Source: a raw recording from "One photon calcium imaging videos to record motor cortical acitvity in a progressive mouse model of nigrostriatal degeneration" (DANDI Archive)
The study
The authors image primary motor cortex (M1) repeatedly, at several ages, in MitoPark mice, a model of progressive nigrostriatal dopamine neuron loss, and in control mice, during a reach-to-grasp task. They ask how cortical activity and skilled movement relate to striatal dopamine loss.

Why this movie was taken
It is one recording of many, not chosen for what it shows; control mouse ncb1892, 20-week age point, freely moving. Excitatory neurons, listed as layer 5 intratelencephalic (IT) cells, express viral CaMKII-GCaMP6f (brighter when calcium rises) in M1 opposite the dominant paw, seen from the side through a prism GRIN lens with a head-mounted microscope. Left: fluorescence with out-of-focus glow; blood vessels look dark. Right: local dF/F minus its 25 px blur, which removes field-wide changes, zeroed at each pixel's 25th percentile; active neurons flash bright, and vessel edges can show with motion or width changes. Recorded at 20 Hz, 7 raw frames averaged per frame (about 0.35 s); 171 frames, 0 to 59.45 s, an excerpt of a longer recording (raw frames 18175-19371 of 25425). No motion or bleaching correction here. No reach times, no scale; the picture may be rotated or mirrored.

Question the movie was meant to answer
Which spots in this control M1 field change in brightness over the minute, when, and are the changes separate or simultaneous?

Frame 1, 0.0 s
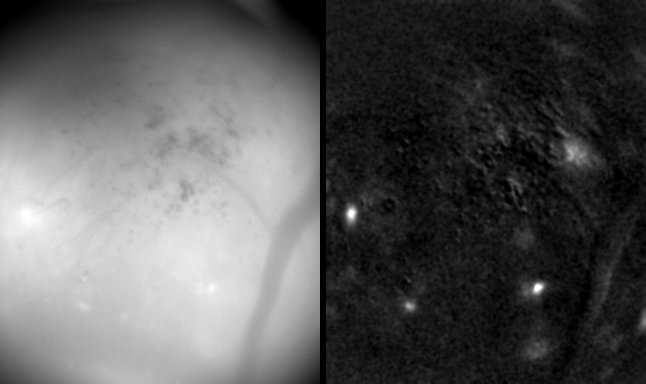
These are excitatory neurons of primary motor cortex, listed as layer 5 intratelencephalic cells, which in other work send axons to striatum and to cortex in both hemispheres. Their output meets dopamine in the striatum, and this control mouse supplies the reference for MitoPark animals that lose that dopamine input. When such a neuron fires, calcium enters through voltage-gated channels and GCaMP6f brightens; a short burst of spikes typically decays over several hundred milliseconds, so 0.35 s frames show bursts rather than single spikes. The minute ahead tests which cells fire, and whether together or separately, though without reach times no event can be tied to movement.

Activity is already sparse but not silent. Three compact spots, probably somata near focus, stand above their own baselines, and each matches a bright point in the raw fluorescence. Broader, softer glows, one beside the dark-speckled region and one below the brightest pair, are probably out-of-focus cells or overlapping neuropil. These signals coexist, but their onsets precede the excerpt, so shared timing is unproven. A large vessel and finer branches absorb light across the tissue; the embossed texture over the dark speckles suggests slight brain motion, not firing.

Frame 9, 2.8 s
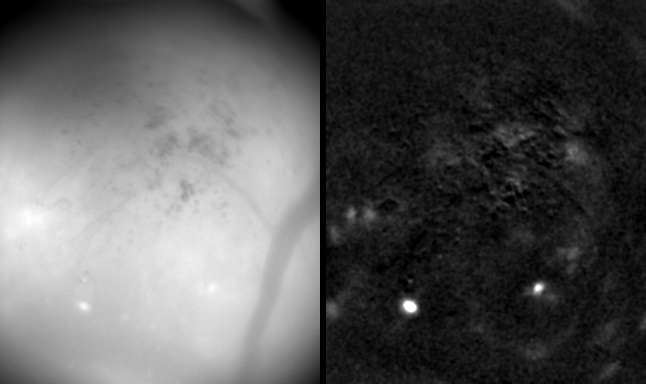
The neurons are changing their activity separately: one cell fires up while another goes quiet. The lower cell far from the large vessel was the weakest of the three compact spots. It brightens clearly by 1.0 s and keeps climbing to 2.8 s, when it also stands out in the raw fluorescence. A climb lasting more than two seconds outlasts a single burst, so repeated spiking is probably adding calcium faster than the cell's pumps and exchangers clear it.

The cell near the bright tissue margin fades smoothly from the first frames and has lost more than half of its signal by 2.8 s, as expected if spiking has stopped and calcium is being cleared. The cell nearer the vessel holds its brightness to about 2.1 s and has barely dimmed by 2.8 s, so it was probably still firing for most of this interval.

The broad glow beside the speckles also weakens. From 2.4 s, faint patches appear near the vessel and around the fading marginal cell, perhaps deeper cells or neuropil. Brain motion continues, but it cannot easily explain opposite changes in cells that stay in place.

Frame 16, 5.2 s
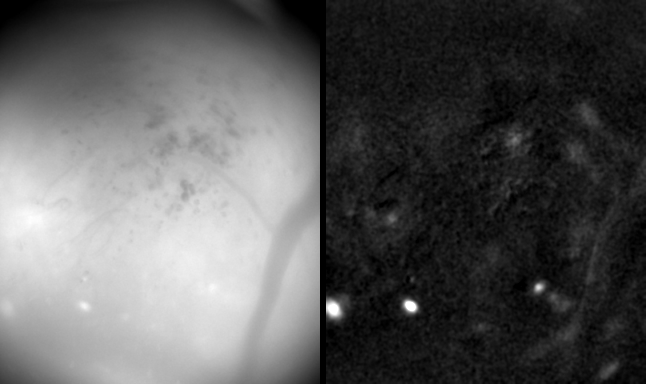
A fourth neuron joins the activity just as the lower cell passes its peak. At the edge of the field, level with the lower cell, a glow that starts near 2.4 s strengthens by 3.5 s and is bright by 4.2 s. By 5.2 s it is compact and also visible in the raw fluorescence. A rise spread over almost three seconds suggests repeated spiking in that cell. Motion carrying it into view is less likely, because the other cells hold their positions.

The lower cell peaks near 3.8 s and has lost about a third of its signal by 5.2 s, although it still looks nearly as bright. Its spiking has probably slowed or stopped while calcium is cleared. The cell nearer the vessel dims more slowly, so these cells overlap without sharing one time course. Between it and the vessel another compact spot rises to a peak near 4 s and falls by almost half by 5.2 s, probably a neighbouring neuron firing a brief burst.

The patches at the bright tissue margin fade, while another weak spot appears beside them at 5.2 s, too briefly seen to call a cell. The large vessel's edge brightens from 4.9 s, probably through motion or a change in width.

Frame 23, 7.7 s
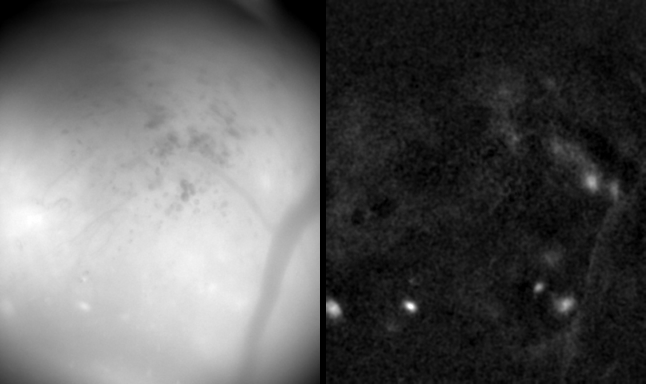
The active set is shifting toward the large vessel, as new cells rise while two established ones quiet down. Beside the cell nearer the vessel, and closer to the vessel than the spot that flashed near 4 s, a faint patch at 5.2 s strengthens gradually and is compact by 7.7 s, so a neighbouring neuron is probably firing repeatedly. The original cell dims by about a third over the same time, so the pair does not share one time course.

Near the junction of the fine branch and the large vessel, another spot rises faster, from barely visible at 6.3 s to bright by 7.0 s. It stays bright and has a counterpart in the raw fluorescence, as expected for a neuron starting a burst. The elongated glow leading into it may be neuropil, dendrites or defocused neighbours. A smaller spot on the vessel edge is less certain, because that edge also brightens with motion or width changes.

The lower cell loses about half of its signal between 5.2 and 7.7 s and the edge cell somewhat less. Both fall smoothly, as expected when calcium is cleared after a burst; some continued spiking is possible but not shown. The weak spot at the bright tissue margin disappears.

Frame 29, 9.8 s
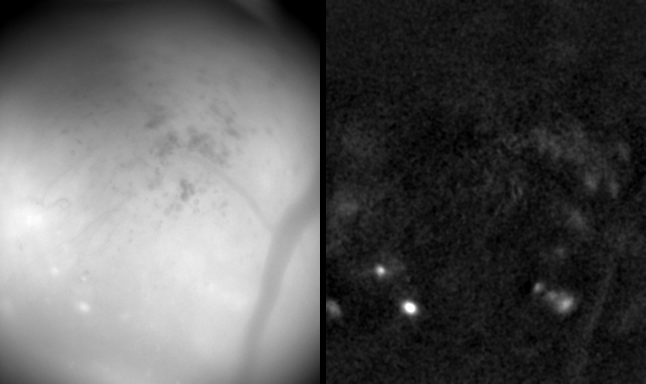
Two neighbouring neurons far from the large vessel are now rising together, but not from the same start. A cell close to the lower cell, dark at 7.7 s, is faintly visible at 8.7 s and climbs to a bright point by 9.8 s, with a raw-fluorescence counterpart. The lower cell, after its earlier decline, brightens again only from 9.4 s. It probably entered a second bout of spiking, adding calcium faster than it is cleared. A lag of roughly 0.7 s argues against one synchronous event, though it does not show that one cell drives the other.

Meanwhile, the spot near the vessel junction has mostly faded by 8.7 s, suggesting that its burst ended, and the edge cell keeps dimming. The pair nearer the vessel stays active, with a patch filling in between them from 9.4 s, perhaps another cell or neuropil. The soft glow above them brightens briefly at 8.0 s, then fades. The speckle texture reflects brain motion, which would not selectively brighten two cells while others dim.

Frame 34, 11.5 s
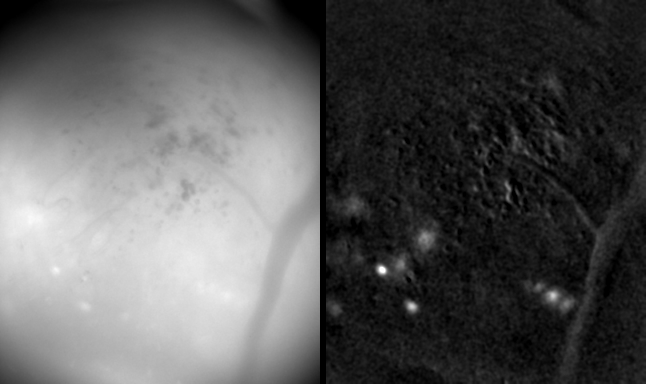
The two neighbouring neurons that rose together now part ways. The lower cell holds its second peak until about 10.1 s, then fades steadily, as expected when spiking slows and calcium is cleared. Its neighbour, which had been quiet before this rise, keeps climbing to about 11 s and is still bright at 11.5 s, only slightly below its peak, so its firing outlasted the lower cell's. Their bouts overlap but end separately.

Activity also spreads around that neighbour. A softer glow farther from the lower cell emerges at 10.5 s and grows through 11.2 s, while a patch beside the neighbour strengthens. Their blur suggests deeper cells or neuropil.

Near the large vessel, the patch between the pair becomes compact and is the brightest of the three by 11.2 s, while the cell nearest the vessel dims. It sits where a spot flashed near 4 s, which favours a third neuron firing again over shared neuropil. A broad glow near the vessel junction peaks at 10.1 s and fades.

The speckles and vessel edges stand out only from 11.2 s, probably through brain motion, after these changes had begun.

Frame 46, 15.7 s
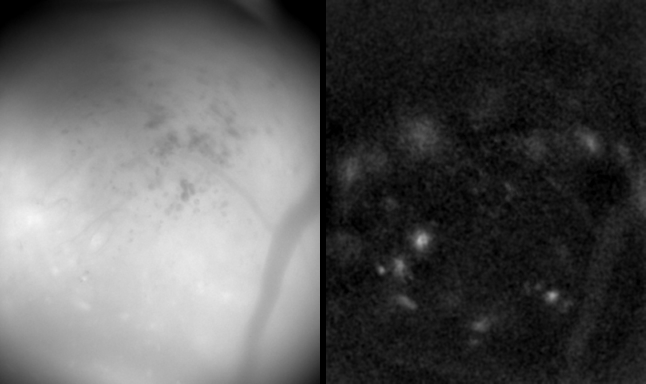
Activity passes between adjacent cells, then soft signals build in several parts of the field. The neighbour of the lower cell fades from about 12 s apart from a small bump near 12.6 to 12.9 s, when another compact spot touching it peaks; that spot has lost about half of its signal by 13.6 s, probably a second neuron firing a brief burst. The softer glow beyond them is largest near 12.6 s and persists, whereas the patch between is strongest around 13.6 to 14.3 s. Both keep rounded, stable centres, which now favours defocused somata over shared neuropil.

In the three-cell cluster near the vessel the middle member dips at 12.9 s, brightens again to a higher peak at 14.0 s and then fades, probably a renewed burst, while its flanking cells dim. The lower cell nearly fades by 15.0 s; the elongated signal beside its position at 15.7 s may be a different cell or a dendrite.

Around 14.7 to 15.7 s, several soft patches begin to rise in the speckled half of the field and one toward the opposite margin. They start close together but climb at different rates, and no more signals rise here than at many other moments, so one shared input is not shown. Speckle texture is weak, arguing against motion, but blood-flow changes remain possible, especially beside the vessel.

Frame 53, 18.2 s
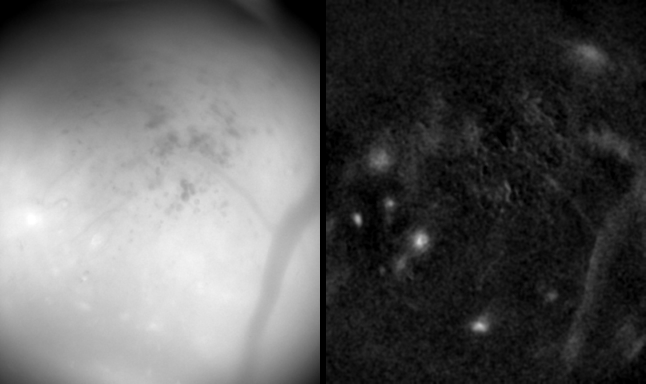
The soft activity breaks up into separate time courses while compact cells take over. In the speckled half, the largest soft patch peaks around 16.4 to 16.8 s and then fades. The patch near the bright margin is nearly gone by 17.5 s, while its neighbour, building since about 15 s, is rounded and still at its brightest at 18.2 s. This handover favours several defocused cells over one shared input or blood-flow change.

In the bright tissue below, a compact neuron flashes from 16.8 s, is strong by 17.5 s and already weakens by 18.2 s, so its burst was probably short. A second spot beside it appears at 17.1 to 17.5 s, slightly later, and follows much the same course, but it lies on a curled dark structure, so motion there could contribute.

The patch toward the opposite margin sharpens into a bright soma as the vessel cluster's middle cell fades, while the glow beyond the lower cell's neighbour stays active. Speckles and vessel edges strengthen late, so the new glow near the dark margin is not clearly neuronal.

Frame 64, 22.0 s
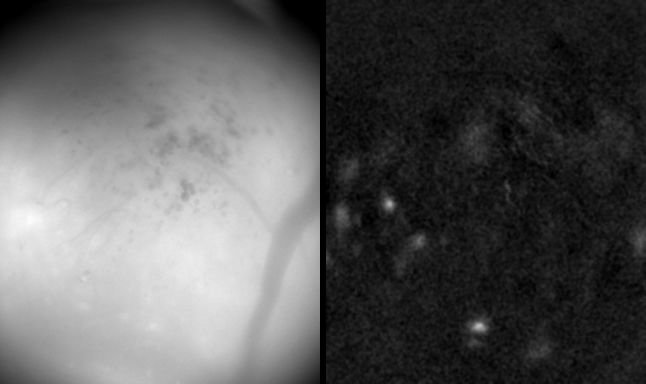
Activity thins out over about two seconds, then returns in a different set of cells. The neuron on the curled dark structure is nearly lost from 19.6 to 20.6 s, reappears faintly by 21.0 to 21.3 s and is bright by 22.0 s. Its earlier partner fades throughout, and the weak speckle texture now argues against motion, so these are probably two separate neurons. The partner halves quickly, then keeps a dimmer signal past 20.6 s; slow calcium clearance or a little further spiking could leave such a tail.

The soma toward the opposite margin dims until about 20.6 s and then recovers, probably through renewed spiking. The bright cell between them holds steady to about 19.2 s and then declines, its softer tail outlasting the peak. A defocused glow nearer the vessel rises at 18.9 s and weakens after 20.3 s.

From 21.3 s, soft patches emerge at the bright margin and in the speckles, probably deeper cells or neuropil. The dark-margin glow disappears, its origin unresolved.

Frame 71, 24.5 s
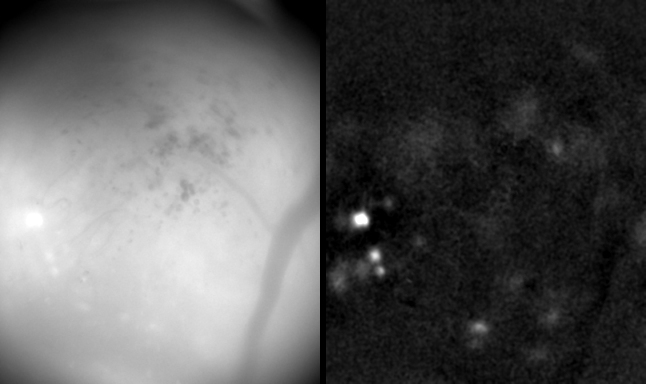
Four neurons near the bright tissue margin ramp up within about a second of one another, making this the strongest local recruitment so far. Beside the soft marginal patch, the neuron that flashed at 17.5 s brightens again slowly to 23.8 s. At 24.1 s it jumps, and a second soma touching its inner side switches on, so the two are briefly resolved side by side. By 24.5 s they merge into one intense signal that stands out in the raw fluorescence. Below them, two adjacent somata appear by 23.8 s. The one farther from the bright pair leads, peaks by 24.1 s and dims slightly by 24.5 s, while its partner still brightens. The leader lies exactly where the lower cell's neighbour fired from 9 to 13 s, so it is probably that neuron again. The staggered starts may reflect shared input, but these cells do not fire identically.

The curled-structure neuron fades from 23.1 s, before the jump, so its decline began independently. The dark halo around the bright pair comes from background subtraction and does not show inhibition.

The earlier soft patches in the speckled half vanish by 23.1 s. Others form from 24.1 s, and a compact spot, probably a cell, joins at 24.5 s.

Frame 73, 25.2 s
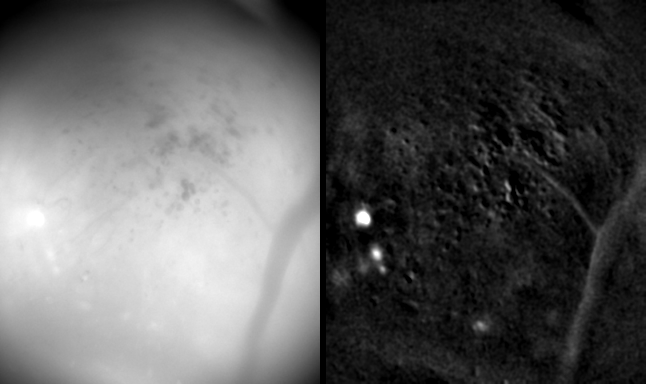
The marginal neurons still hold raised calcium while the brain shifts abruptly beneath the lens. In the bright touching pair the outer neuron drops by 25.2 s, partly perhaps through the shift, while the inner one stays at the display's ceiling. Whether it is still firing cannot be told from this. Of the adjacent somata below, the early leader dims further while its partner climbs to about 24.8 s and remains bright, which strengthens the case that they respond separately to any shared input.

Soft patches between this group and the large vessel weaken by 24.8 s, before the main shift, so some of their decline is probably real calcium clearance. The compact spot in the speckled half persists at 24.8 s, but its loss at 25.2 s cannot be separated from motion.

At 25.2 s the marginal cells move together, and the speckles, fine branch and entire large vessel change within one frame. The displacement is less than a tenth of a soma's width, yet it is the largest step so far. That speed favours displacement, perhaps with defocus or motion blur weakening vessel contrast, over vascular dilation. The shift may accompany a head or body movement, but no behaviour is shown.

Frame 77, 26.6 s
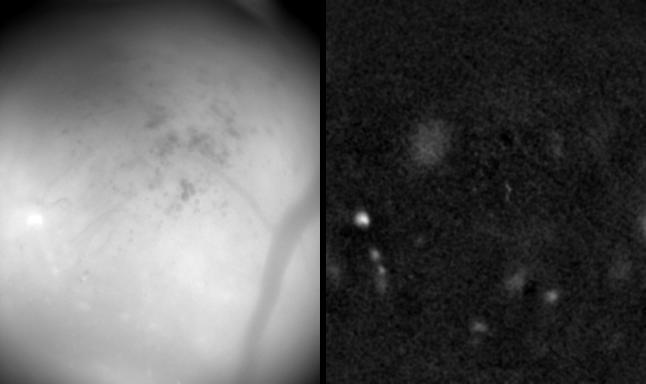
The marginal burst is winding down as other cells take over, and the brain settles back toward its earlier position. What remains of the bright touching pair is mainly its inner neuron, which shrinks and dims gradually after 25.5 s, so its spiking has probably slowed while calcium is cleared. Of the somata below, the late partner drops most clearly between 25.2 and 25.9 s, whereas the early leader stays nearly level. By 26.6 s they look similar, so their decays differ as their onsets did. A soft glow appears beyond the leader at 25.9 to 26.2 s, perhaps a deeper cell or a dendrite.

Nearer the large vessel, a compact neuron is barely visible at 25.9 s and clear by 26.6 s, beside a softer patch that strengthens from 25.5 s. It sits where the middle cell of the vessel cluster fired between 9 and 16 s, so that neuron has probably begun another bout. In the speckled half, a broad glow grows from 25.9 s where the largest soft patch peaked near 16.5 s, even as speckle and vessel texture fade. Motion is therefore an unlikely cause; a defocused cell or neuropil active again is more probable, though a local blood-flow change remains possible.

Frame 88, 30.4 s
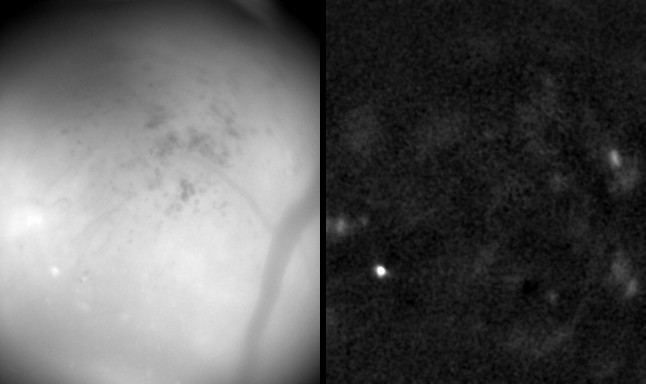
The early leader of the marginal pair fires a third and stronger bout on its own, after its group has largely quieted. It fades almost to baseline by 29.0 s, starts again at 29.4 s, is bright and compact by 29.7 s and brighter still at 30.4 s, about twice its peak near 24 s, with a clear raw-fluorescence counterpart. Its partner stays dim and the formerly brightest neuron keeps declining, so renewed spiking in one cell is more likely than another shared input. Soft spots beside the group at 28.0 s fade, but a glow near the margin returns by 30.4 s, perhaps a defocused cell.

The compact neuron nearer the large vessel peaks around 27.3 s and slowly dims. The broad glow in the speckled half fades after 28.0 s and does not return when motion settles, so its loss is probably real.

Brain motion is strong from 28.7 to 29.7 s. Patches flanking the large vessel grow during it, but still stand out at 30.4 s, when the vessel edges are quiet, so at least some are probably active neurons. A small spot beside one of them brightens only from 30.1 s, as the motion ends, which supports that reading.

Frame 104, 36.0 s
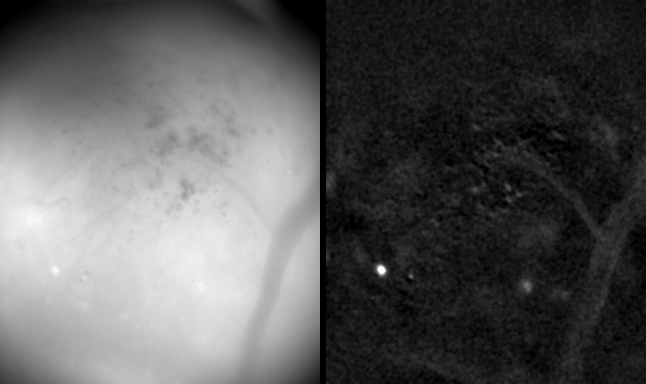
The early leader of the marginal pair fires again before its last bout has fully decayed. Its signal falls by half from 30.4 to 32.9 s, turns upward at 33.2 s and reaches its highest level yet near 34 s, so spiking probably stopped or slowed and then resumed. It still looks strong at 36.0 s, but has already lost almost a third of that peak. Its former partners stay quiet.

Meanwhile a neuron between this group and the large vessel switches on. Its position was below its own baseline at 30.4 s, glows faintly by 31.8 to 32.2 s, forms a bright soma with a raw-fluorescence counterpart by 33.2 s, peaks near 33.9 s and then fades. It rises before the strong motion, while the leader is dimming, so the two bursts are not synchronous.

The patches beyond the vessel fade by 33.2 to 34.3 s, largely before the motion, which favours calcium clearance. Two soft patches past the speckles appear at 33.2 s, probably defocused cells.

From 34.3 s, speckles and vessels stand out together, suggesting displacement or a focus change, though altered blood absorption could contribute.

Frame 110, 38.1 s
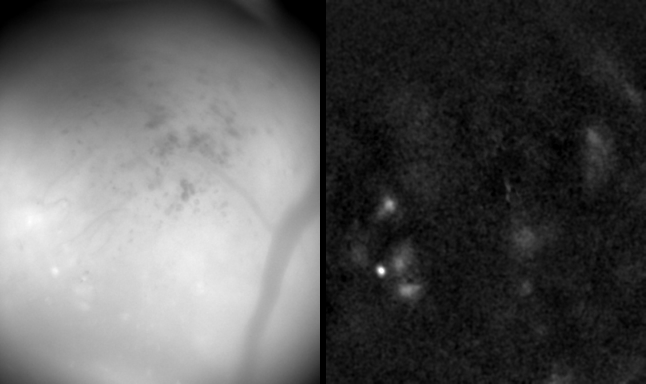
Several neurons around the early leader join within about a second, turning solitary bouting into local recruitment. The leader's soma shrinks gradually, so its spiking has probably slowed. A soft patch beside it, faint at 36.4 s, strengthens through 37.8 s. The neuron on the curled dark structure appears at 37.4 s and is bright by 37.8 s, just as another soma below the leader emerges and keeps brightening to 38.1 s. Close but staggered onsets suggest shared excitatory input, with each cell responding differently. Speckle texture briefly returns at 37.4 s, but the cells stay bright once it subsides, so motion is unlikely to explain them.

Beyond the speckles, a spot rises earlier, from 36.7 s, and extends into an elongated glow, probably defocused cells or neuropil. The neuron nearer the large vessel dims as a broad glow beside it strengthens, so activity is not rising uniformly. The vessel signal fades by 37.8 s, consistent with the brain returning toward its earlier position or focus.

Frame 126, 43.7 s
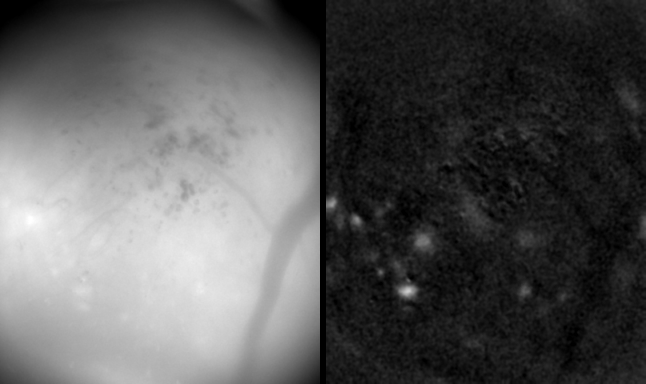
The neurons around the early leader let their shared burst lapse, and a partly different set is then recruited next to the bright margin. The leader dims steadily from 38.1 s and is nearly lost by 43.7 s, following one smooth decay that began near 34 s; clearance from a heavily loaded cell or tapering spikes would both fit. The soft patch beside it and the soma below both peak near 39 s, but the soma becomes the fainter of the two by 42.0 s, then rises abruptly by 42.7 s and stays bright, as expected of a second burst.

Around the curled dark structure, the signal is almost gone by 39.9 s and returns at 40.9 s with a different orientation before elongating by 42.0 s, probably as two or more overlapping cells. Beside it, the outer neuron of the bright marginal pair flashes at 42.7 s, together with the soma. Speckle texture is weak then, favouring shared input over motion. By 43.7 s this neuron has dimmed, although motion has returned. A soft signal nearer the vessel has become rounded, where the persistent glow of 11 to 20 s lay, so it is probably that defocused cell active again.

The neuron nearer the large vessel brightens separately between 39.9 and 40.9 s, as the broad glow beside it weakens.

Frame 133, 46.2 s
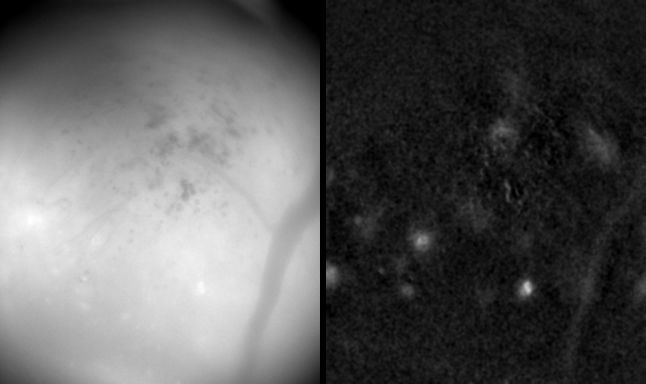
The active set moves away from the bright margin, as the cells there quiet and the neuron nearer the large vessel starts a stronger bout. That neuron stays weak until 44.4 s, rises from 44.8 s, is bright by 45.5 s and brighter still at 46.2 s, with a clear raw-fluorescence counterpart. It rises before the vessel shifts, so renewed spiking is more likely than motion. The soma below the early leader dims over the same two seconds, probably as its second burst ends and calcium is cleared, while the rounded cell beyond it persists and sharpens, supporting a soma. A separate cell at the margin appears around 44.4 s and stays active.

At the speckles' near edge, a broad glow peaks around 44.8 to 45.5 s, then fades. A second glow within the speckles begins faintly at about 45 s, and a third, toward the large vessel, appears abruptly at 46.2 s. These are probably defocused cells or neuropil active in turn, but strong motion at 45.8 s leaves the later two less certain.

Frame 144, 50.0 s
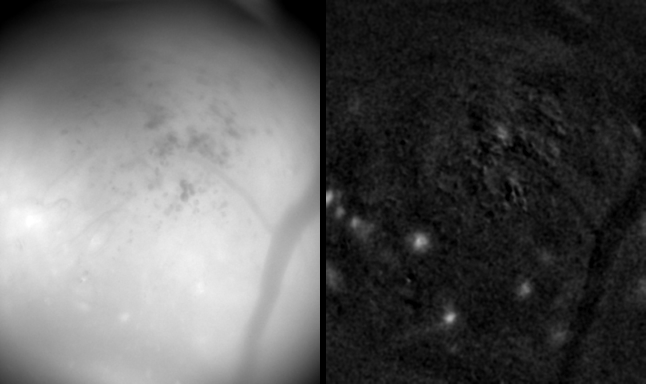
Activity swings back to the bright margin, where several neurons build overlapping bursts as the neuron nearer the large vessel tapers. The rounded cell brightens steadily from 46.2 s to about 48.3 to 48.6 s, then dims, a ramp too long for one burst, so repeated spiking probably outpaced calcium clearance. Two touching spots appear at the margin by 46.9 s. A neuron at the field edge, weak at 47.6 s, becomes intense by 48.3 s, peaks near 48.6 s and is much dimmer by 50.0 s. Weak speckle texture during these rises favours loosely shared input over motion. The outer spot of the touching pair disappears by 48.3 s, but background subtraction beside the edge cell may hide it.

The glow within the speckles strengthens as motion eases, supporting real activity, whereas the one toward the vessel vanishes by 46.9 s and stays uncertain.

From 49.3 s another compact neuron below the group brightens, and by 50.0 s it is bright, with a raw-fluorescence counterpart. It starts before the speckle texture strengthens at 50.0 s and the other cells stay in place, so a burst is more likely than motion.

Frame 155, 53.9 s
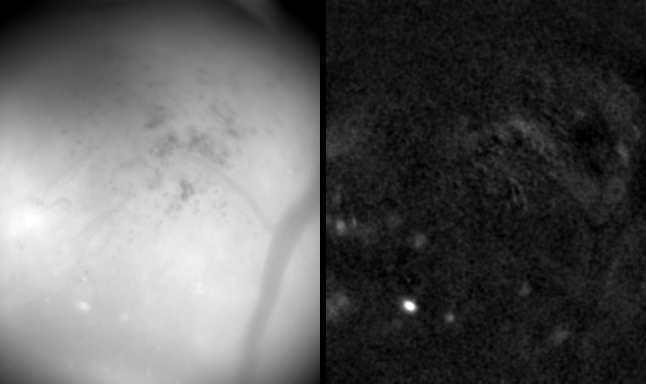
One neuron enters a long, dense bout while the active cells around it wind down. Beside the neuron that brightened at 50.0 s, it is at most faint until 51.8 s, appears by 52.1 to 52.5 s, is bright by 53.2 s and intense by 53.9 s, with a clear raw-fluorescence counterpart. It lies exactly where the lower cell fired in the first 15 s, so it is probably that cell returning after more than half a minute near baseline. A climb lasting almost two seconds suggests repeated spiking that lets calcium accumulate. It continues as speckle texture weakens and neighbours hold position, arguing against motion.

The earlier neuron dims gradually over almost four seconds, and the rounded cell and the neuron nearer the large vessel decline similarly. Falls this slow are usual for bright cells in this field, so tapering firing and slow clearance cannot be told apart. The edge cell is nearly lost by 51.8 s, but two small spots farther inside the margin return at 52.1 s, dim, and one strengthens by 53.9 s, probably renewed spiking.

By 53.9 s, broad bright and dark areas form beyond the large vessel's junction. Focus or blood-flow changes could explain these, so they are not clear evidence of firing or inhibition.

